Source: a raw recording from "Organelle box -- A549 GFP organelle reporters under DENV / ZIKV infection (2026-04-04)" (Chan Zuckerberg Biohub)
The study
Live A549 human lung adenocarcinoma cells, each well carrying one GFP-tagged organelle marker, were imaged in 3D on a spinning-disk confocal, uninfected or after adding Dengue or Zika virus. For this marker there is one well per condition.

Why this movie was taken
It is one of 9 Zika fields with this marker, part of a systematic collection comparing organelles across conditions; it was not chosen for what it shows. Two grey panels show the same field. Left: GFP-tagged NCLN, an endoplasmic reticulum marker, as a maximum projection that may not span the full cell depth (gamma 0.7, fixed contrast; brightest parts can saturate). Right: label-free phase, one plane, reconstructed from brightfield. No channel reports which cells are infected. Five frames, at 0, 6, 12, 18 and 24 h after the first; filming began an unspecified few hours after virus was added, dose not given. 0.352 µm per pixel. Cells can move, divide or detach unseen between frames. Bleaching, drift and focus are uncorrected. Fields of one well may overlap and are not independent replicates.

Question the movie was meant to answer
Do the distribution and brightness of the ER marker, and the shape and number of cells, change over 24 h in the Zika well, and if so how, compared with the uninfected and Dengue wells?

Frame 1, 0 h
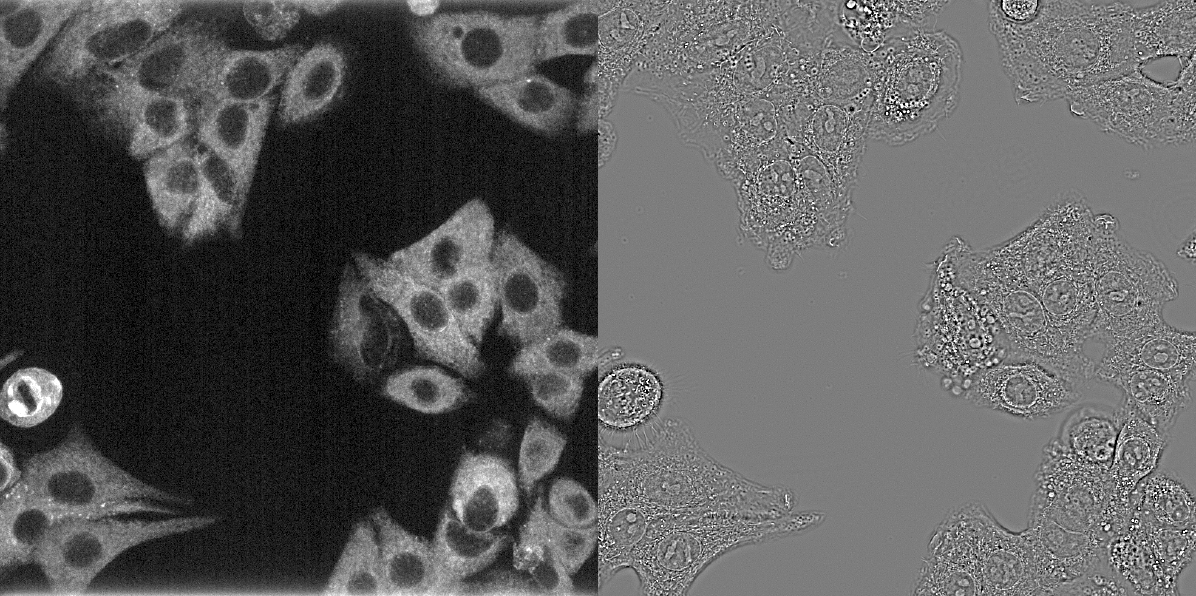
These are A549 lung epithelial cells, and GFP-NCLN reports the membrane of their endoplasmic reticulum (ER). In other work NCLN (nicalin) partners with NOMO and TMEM147 in a complex that helps the translocon insert multi-spanning membrane proteins [PMC7505659]. Zika depends on this organelle: its polyprotein is made and threaded through the ER membrane, and replication compartments form as invaginations of it, often gathering near the nucleus. The experiment asks whether that takeover reshapes the ER or costs the cells their shape and survival.

Most cells still look healthy, lying flat in cohesive islands with open substrate between them. Their ER fills the cytoplasm as a fine, fairly even haze around dark nuclei, with faint envelope rims in some. One rounded, bright cell at the left has a dark bar-like exclusion inside, probably a mitotic cell whose ER is kept off the chromosomes and spindle. Saturated NCLN clumps flank the bar; a dividing cell in the uninfected well shows similar ones, so they need no virus.

Two attached cells stand out. One in the lower cluster carries a dense ER mass on one side of its nucleus, which could be early viral remodelling or simply a thicker, rounder cell. Another, on the edge of the central island, is dim in NCLN and crowded with vesicles and blebs in phase, probably stressed. A granular, vesicle-filled body at the top edge and another in the lower cluster, both with patchy NCLN, are probably dying cells or debris, a low background of loss already present. Without an infection reporter, and hours after virus addition, none of these can be called infected.

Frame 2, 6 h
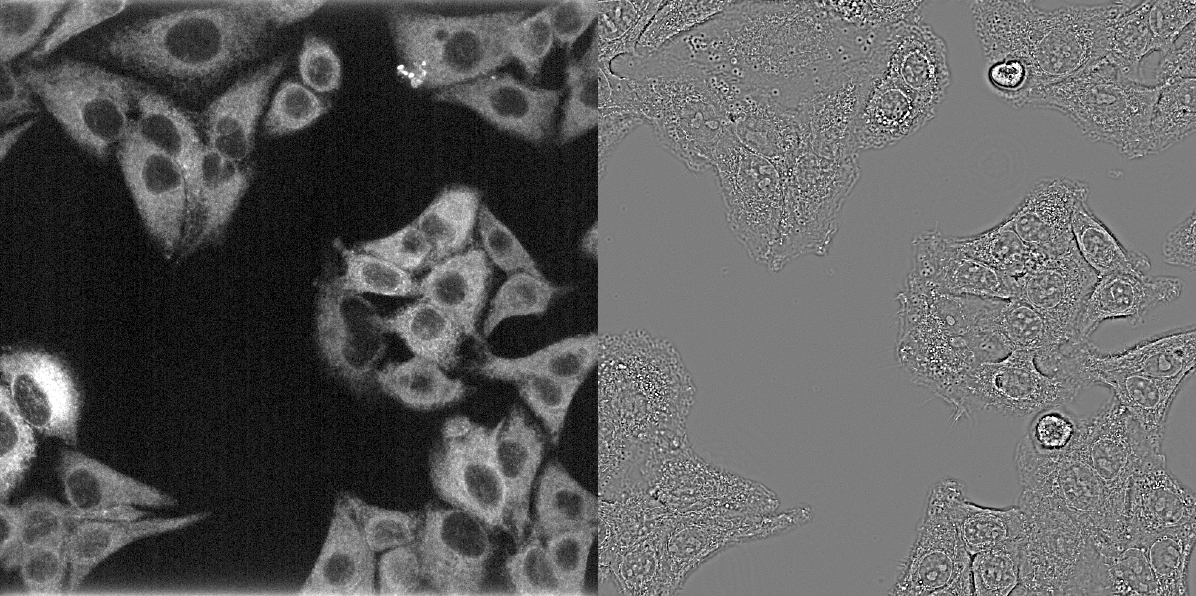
Over these six hours the population mainly grows, with no field-wide collapse of the ER. The central island now holds more, smaller cells, and the single oval cell beside the upper cluster has become a close pair, so several cells have probably divided unseen. The rounded cell at the left has given way to spread, NCLN-bright cells, which fits a mitotic exit, though one may be a neighbour that was already there.

Both cells singled out earlier now look less alarming. The dense ER mass in the lower cluster has evened out around its nucleus, suggesting thickness or shape rather than progressive viral remodelling. The dim cell stays attached and has lost most of its blebs and vesicles, which argues against it dying.

Two island cells show slightly coarser, brighter ER near the nucleus, possibly early remodelling but within ordinary variation. Near the upper-right cells, NCLN has broken into bright clumps in a small, refractile body, probably a dead cell. A second small refractile body, with only weak NCLN, now lies on the lower cluster, close to where a rounded, NCLN-poor cell sat at 0 h. Two such bodies are background-level loss and cannot be pinned on Zika.

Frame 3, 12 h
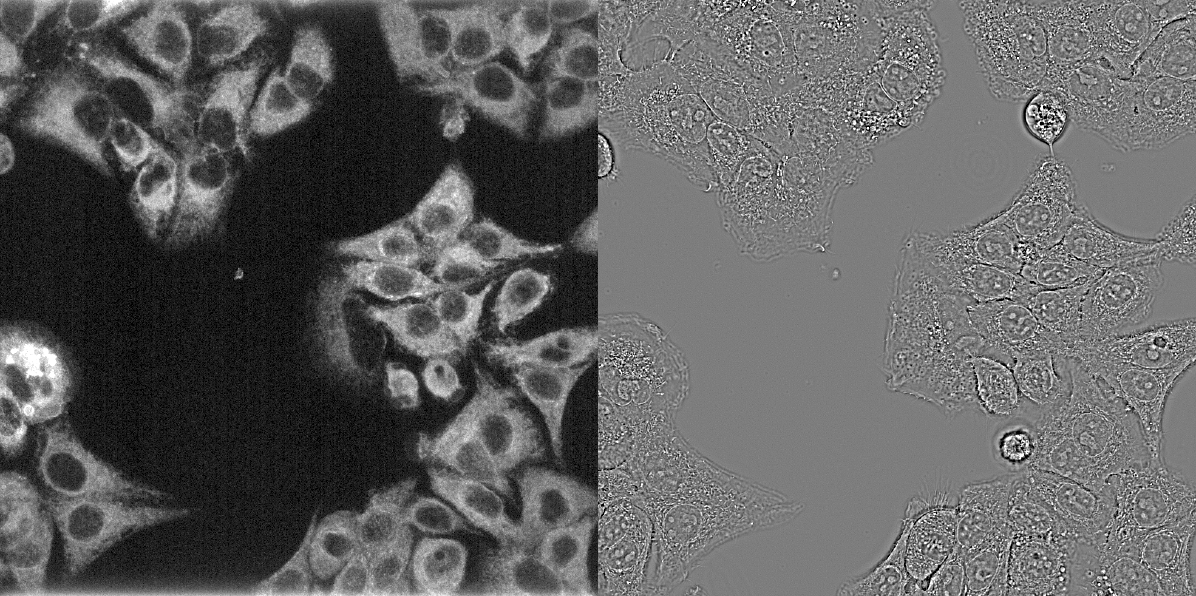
The population is still dividing and holding together, while the ER of a minority of cells becomes less even. In the central island, two small neighbouring cells now sit where one spread cell was, probably its daughters. In the upper cluster, two compact cells carry dense NCLN against their nuclei; they may also be recent daughters, with ER still gathered after mitosis, or cells beginning Zika-driven ER remodelling. In other cells Zika draws ER into dense perinuclear compartments from about 16 h after infection [PMC10754076]. Nuclear rims look sharper in many cells, which a focus change could also produce.

The bright cell at the left now holds saturated NCLN clumps beside several dark exclusions, although it remains spread. Phase shows rounded nuclear outlines where the exclusions lie, so they are probably a lobed nucleus or several nuclei rather than vacuoles. Because the cell at this site was already saturated in clumps while rounded at 0 h, ER stacking from excess tagged protein is at least as plausible as viral remodelling.

Two refractile, granular rounded bodies show little NCLN, so they are probably dead or dying cells; the upper one is tethered to the island by a thin strand, and the lower one is probably the body that already lay on the lower cluster at 6 h. The once-blebbing dim cell remains spread, supporting survival.

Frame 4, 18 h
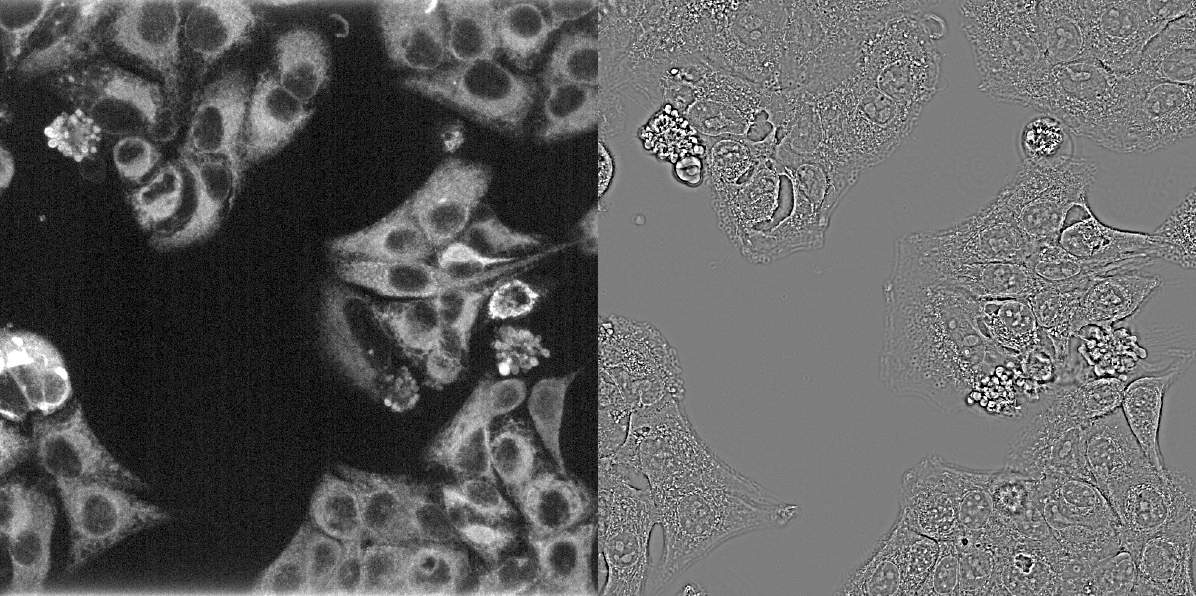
Cell death has become conspicuous: three cells now break into clusters of blebs, one in the upper cluster and two in the central island. NCLN remains in many of these blebs, so ER is probably being carried into them as the cells fragment, an apoptosis-like form. One lies where a small compact cell sat at 12 h; that pair may have been daughters, but compactness may also have preceded death in at least one.

In two other cells the ER has been rearranged before any rounding. An island cell that had smooth NCLN now wears a bright, beaded ring of it, and one of the compact upper cells has dense ER broken into clumps around an indented nucleus; in phase both still show a clear nucleus and neither has rounded up. An island neighbour holds bright NCLN heaped on one side of its nucleus and tapering to a point, yet it too looks flat in phase, so this is ER gathering more than retraction. In the persistently bright cell at the left, saturated clumps remain and NCLN outlines large smooth exclusions. At least one matches a rounded nuclear outline in phase, so nuclei are likelier than the ER-derived vacuoles Zika causes in other cells.

Most cells keep an even ER and stay attached. Late infection fits this patchy death, and three fields of the uninfected well show no comparable blebbing at this time, which favours infection over ageing of the culture, though there is only one well per condition.

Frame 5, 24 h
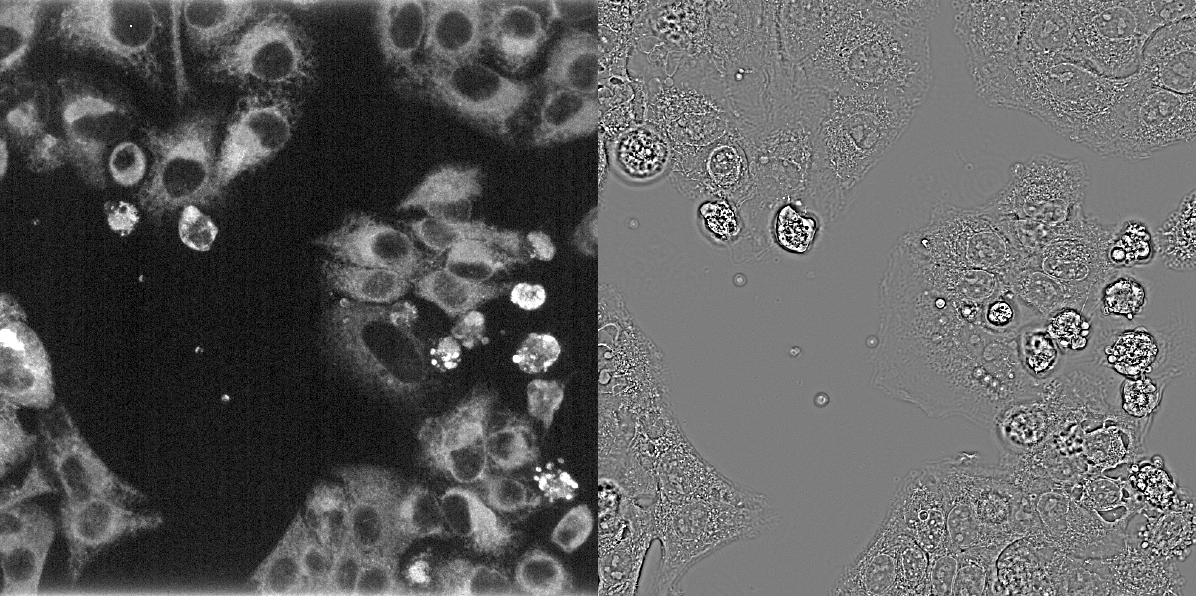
Cell death has spread: about a dozen rounded, refractile, mostly NCLN-bright bodies now sit along the islands, concentrated at the edge of the central island, against about six at 18 h. The dying cells probably shrink and compact their ER, which would brighten NCLN without new synthesis. A condensed, very bright body sits where the island cell with beaded ER was, so that rearrangement probably preceded its death. In the upper cluster, the cell with clumped perinuclear ER is no longer spread, and two condensed bodies lie at the cluster's retracted margin; it is probably one of them. Its compact neighbour remains smooth and round.

Several surviving cells, in the upper cluster and also the lower one and the central island, hold dense NCLN on one side of the nucleus, with a thinner, lacy periphery in the upper cells. In other work Zika gathers ER into such perinuclear compartments and leaves the rest sparser [PMC10754076], though cell flattening could contribute. The island cell with heaped ER is among the survivors, so one-sided ER does not mean imminent death. The persistently bright left cell, now partly out of view, stays attached and keeps its saturated clump. The once-blebbing dim cell also survives.

Cell cover falls over these six hours, whereas three uninfected fields kept filling in, with few refractile bodies and mostly even ER. In A549 cells one Zika strain at high dose causes rounding from about 24 h after infection [PMC9431523], but another at low dose killed few wild-type cells over six days [PMC7349056]. Death here fits Zika cytopathic effect, but one well per condition and no infection signal leave the cause of any single death open.

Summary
The NCLN-labelled ER is where A549 cells make membrane proteins and where Zika would translate its polyprotein and build replication compartments. At 0 h most cells were flat and cohesive, with an even ER filling the cytoplasm and only a few granular or rounded bodies. Through 6 and 12 h the islands gained smaller cells, probably by unseen divisions, and refractile bodies stayed few. At 12 h a minority of cells had uneven ER: two compact upper cells held it densely against their nuclei. The brightest cell held saturated clumps, but clumps were there in the mitotic cell at 0 h and persist to 24 h, and a dividing uninfected cell shows similar ones, so this cell is weak evidence for virus. By 18 h three cells were breaking into NCLN-containing blebs, an apoptosis-like form, and two that had not rounded up had clumped ER. By 24 h about a dozen condensed bodies, mostly NCLN-bright, lay along the islands, and several survivors in three cell groups showed one-sided perinuclear ER, with a lacy periphery in the upper cells. Most cells were still attached. This order, growth then patchy ER change and death, fits spreading or asynchronous infection, but no signal identifies infected cells.

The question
Largely answered for the fields compared: this one, a second Zika field, three uninfected fields and one Dengue field. Here, the ratio of the brightest 5% of ER to the median in attached cells rises from about 1.8 to 2.3 over 24 h as ER gathers beside nuclei. It rises likewise in the second Zika field (1.75 to 2.3), where compact perinuclear masses are clear by 12 h, but stays at 1.7 to 1.9 in the uninfected fields. Dengue changes less (1.9, peaking near 2.2 at 12 h). Overall ER brightness does not rise in attached cells; it falls by about 20% here and 13 to 15% in uninfected fields, where bleaching or cell spreading may contribute. Brightening is mainly in rounded, dying cells, probably through compaction. Cells cover about 39% of this field at 0 h, 47% at 12 and 18 h and 42% at 24 h, while uninfected fields fill in steadily to 61 to 78%. Refractile, blebbing material grows from about 1% to 6% of the field, similarly in Dengue, and stays near 1% or less without virus. So growth arrest and death are shared by both infected wells, and sustained perinuclear ER gathering is stronger in the Zika fields. One well per condition, with fields that are not independent, limits attribution.

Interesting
1. ER rearrangement can precede rounding. The island cell with a bright, beaded NCLN ring at 18 h still had a clear nucleus and was not rounded in phase, and a condensed body occupied its place at 24 h; a clumped upper cell probably followed the same path. This could be viral remodelling or ER stress starting apoptosis. Confidence is moderate because of the six-hour gap; frequent imaging with a caspase reporter and dsRNA staining would test it.

2. Death clusters along the edge of the central island, with fewer bodies in the upper and lower clusters, while the upper-right cells stay largely intact to 24 h. This could reflect local viral spread, crowding, or drift of detached bodies. The uninfected fields became more crowded without such death, which weakens crowding alone; viral-envelope or dsRNA staining with frequent imaging would test spread.

3. The dim, flat island cell lost its blebs by 6 h and survived. Its dark nuclear region is about 27 µm long at 24 h, roughly twice its neighbours', and was already unusually large at 0 h, so it is not a late response. It could be polyploid or multinucleate and stress-tolerant. Survival is fairly sure, ploidy a guess; DNA staining and tracking would test it. A granular NCLN body overlapping it at 24 h could be engulfed debris, testable by 3D imaging with a lysosomal dye.

